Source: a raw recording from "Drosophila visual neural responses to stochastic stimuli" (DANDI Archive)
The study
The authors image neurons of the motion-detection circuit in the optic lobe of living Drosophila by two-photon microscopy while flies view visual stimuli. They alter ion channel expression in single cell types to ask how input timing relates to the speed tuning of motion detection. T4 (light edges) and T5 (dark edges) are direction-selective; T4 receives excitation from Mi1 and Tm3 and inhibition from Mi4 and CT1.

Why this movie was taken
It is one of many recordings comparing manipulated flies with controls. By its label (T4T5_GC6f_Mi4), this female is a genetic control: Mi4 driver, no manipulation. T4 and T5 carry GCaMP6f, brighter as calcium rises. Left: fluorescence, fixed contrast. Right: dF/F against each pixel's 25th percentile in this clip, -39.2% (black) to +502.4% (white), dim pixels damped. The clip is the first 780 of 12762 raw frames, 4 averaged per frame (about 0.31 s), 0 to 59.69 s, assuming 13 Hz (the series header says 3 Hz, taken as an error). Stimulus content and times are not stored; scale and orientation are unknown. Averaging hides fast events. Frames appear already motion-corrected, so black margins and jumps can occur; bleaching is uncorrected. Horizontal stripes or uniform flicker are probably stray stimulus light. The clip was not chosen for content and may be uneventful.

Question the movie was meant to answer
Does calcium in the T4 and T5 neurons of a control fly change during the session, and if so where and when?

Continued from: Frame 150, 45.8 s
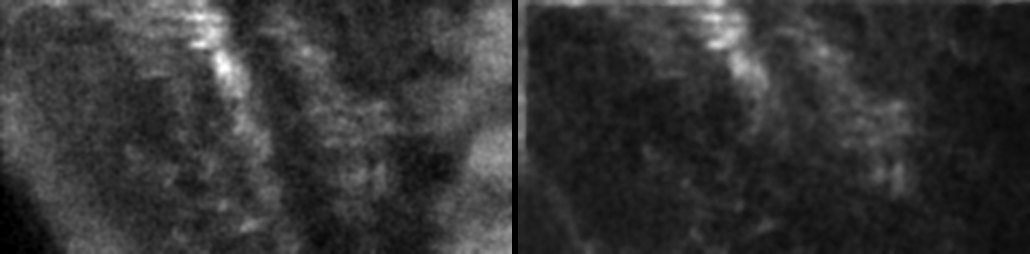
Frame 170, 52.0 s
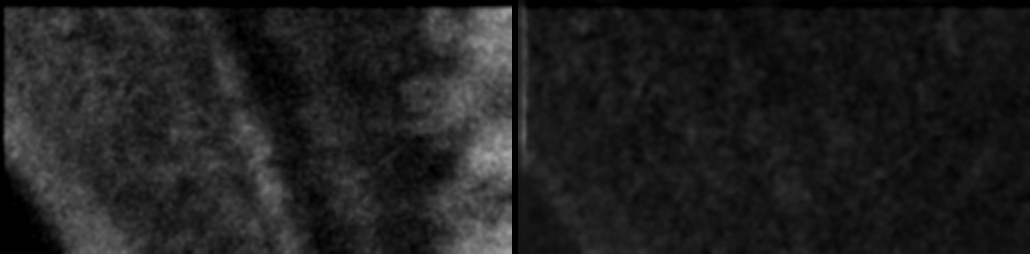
T4 and T5 recover quickly from the fourth wave, then pass through a weak, spread-out period of raised calcium before falling quiet. Each stretch of the strips drops to half within about 0.6 to 0.9 s of its peak. At 46.8 s only the last-recruited end of the gap-facing strip is still raised, at about a fifth of its peak, and it nears baseline by 47.7 s. Processes beyond the gap rise later and hold calcium longer toward the field's edge, including a short streak. There they trail the strip by about 0.6 s, whereas in the first wave, running the other way, they led by about as much. Slow clearance cannot produce a lead, so this favours an offset between the two maps of visual space.

At 48.0 s a faint focus appears in the gap-facing strip, whose nearby stretch is most active at about 49 s. A loose network of processes deeper in the broad neuropil, and its outer border, then rise and are strongest near 51.1 s, without a clear travelling front. Like the oblique response near 36 s, this may be weak drive from poorly matched motion, or spontaneous activity. The region beyond the gap largely stays quiet. By 52.0 s the rise is almost gone; a small tissue shift accompanies this last drop, so a slight change in imaging plane could contribute.

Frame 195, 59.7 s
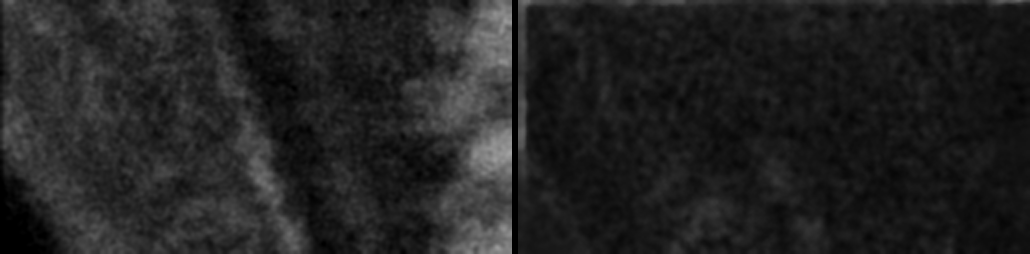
T4 and T5 stay near rest for about 4 s, then one probable lobula plate layer takes up calcium along most of its visible length. From 53.2 to 56.0 s no response stands out. At 57.2 s the gap-facing strip is faintly raised, and by 58.5 s it forms a beaded row of active terminals, with a small, weaker cluster deeper in the broad neuropil. By 59.7 s only traces remain, mainly toward the end where that cluster lay. The tissue shift accompanying the rise persists after the signal has gone, so it cannot explain the response.

Unlike the four waves, this response has no visible travelling front and nearly spares the deeper strip and the region beyond the gap. Widespread motion suiting one layer, or an edge reaching these columns together, could produce it, though a fast sweep could be missed here. The missing response beyond the gap suggests that the active cells' dendrites lie outside this plane or respond too weakly to detect.

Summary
T4 and T5 compare excitation and inhibition from neighbouring points in visual space. Suitable motion depolarises them, and calcium entry brightens GCaMP6f in their dendrites and terminals. In this control fly the population was mostly near rest, with a brief, patchy rise in the first second. Four strong waves followed, at about 13–17, 26–28, 32–34 and 44–46 s. In each, calcium rose abruptly at one end of two parallel strips, probably terminals in neighbouring lobula plate layers, and passed along them in about 1.0–1.4 s as the first-active terminals dimmed, as expected if an edge crossed successive columns. The first two waves ran one way and the last two the opposite way. Processes beyond the dark gap, perhaps dendrites, also became active, at one end of the field about 0.6 s before the strips in the first wave and as much after them in the fourth. Most stretches fell to half within about a second; only the far end of the first wave took 1.5–3 s, so lingering input probably set recovery there. Weaker rises without a clear front occurred near 10, 21–25, 35–38, 48–51 and 57–59 s, some reaching the outer border of the broad neuropil. The cells were near rest at the end.

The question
Yes: calcium in T4 and T5 changes repeatedly, and this clip shows clearly where and when for its first 60 s. Strong responses occupy the two strips and the region beyond the gap, as at 12.6–16.9, 26.2–27.7, 31.7–33.8 and 44.0–45.8 s. Near-rest frames, such as 7.7, 31.4, 40.3–43.7 and 53.2–56.0 s, separate them from the weaker episodes. Local handover between terminals excludes bleaching, and stray light or tissue shift cannot readily explain it. Stimulus times are not stored, but visual drive is well supported. The background, even in the nearly unlabelled gap, is low at about 4–8, 29–31 and 53–57 s and higher between, and four of five other flies in the dataset, two of them controls, show the same cycle of about 24 s, probably stray screen light. The first and third waves fall near brightening phases and the second and fourth near dimming ones, so they may be mainly T4 and mainly T5 responses; this is an inference. The answer is partial for the whole session, of which this is about 6%, and Mi4's role cannot be judged without manipulated flies.

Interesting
1. The stronger strip switches with wave direction. Along most of its length the deeper strip dominated in the first two waves and the gap-facing strip in the two opposite ones, in raw fluorescence change as well as dF/F. Adjacent lobula plate layers 1 and 2, and 3 and 4, prefer opposite directions [PMC5582866], so these may be such a pair. Confidence is moderate; present edges in four directions and map tuning pixel by pixel.

2. Activity beyond the gap leads the strips at one end of the field in the first wave (13.0 against 13.6 s) and trails them there in the fourth (45.7 against 45.1 s), which runs the other way. A lag that changes sign with direction suggests dendritic and terminal maps offset in this plane rather than slow clearance. Confidence is moderate; map receptive fields in both regions and trace single cells.

3. One lobe of the bright tissue roughly doubled in brightness from 15 to 20 s and took about 10 s to fade, and tissue shift within the plane did not explain it. It may be slow calcium in cell bodies. Confidence is low to moderate; identify the lobes with a nuclear marker and check for focus change.

4. Bright terminals curve around quiet cores at 32.0 and 44.6–45.5 s. These could be unlabelled branches of lobula plate tangential cells, which T4 and T5 are known to contact, or simply unresponsive or unlabelled tissue. Confidence is low; label tangential cells in a second colour and check whether their branches fill the cores.

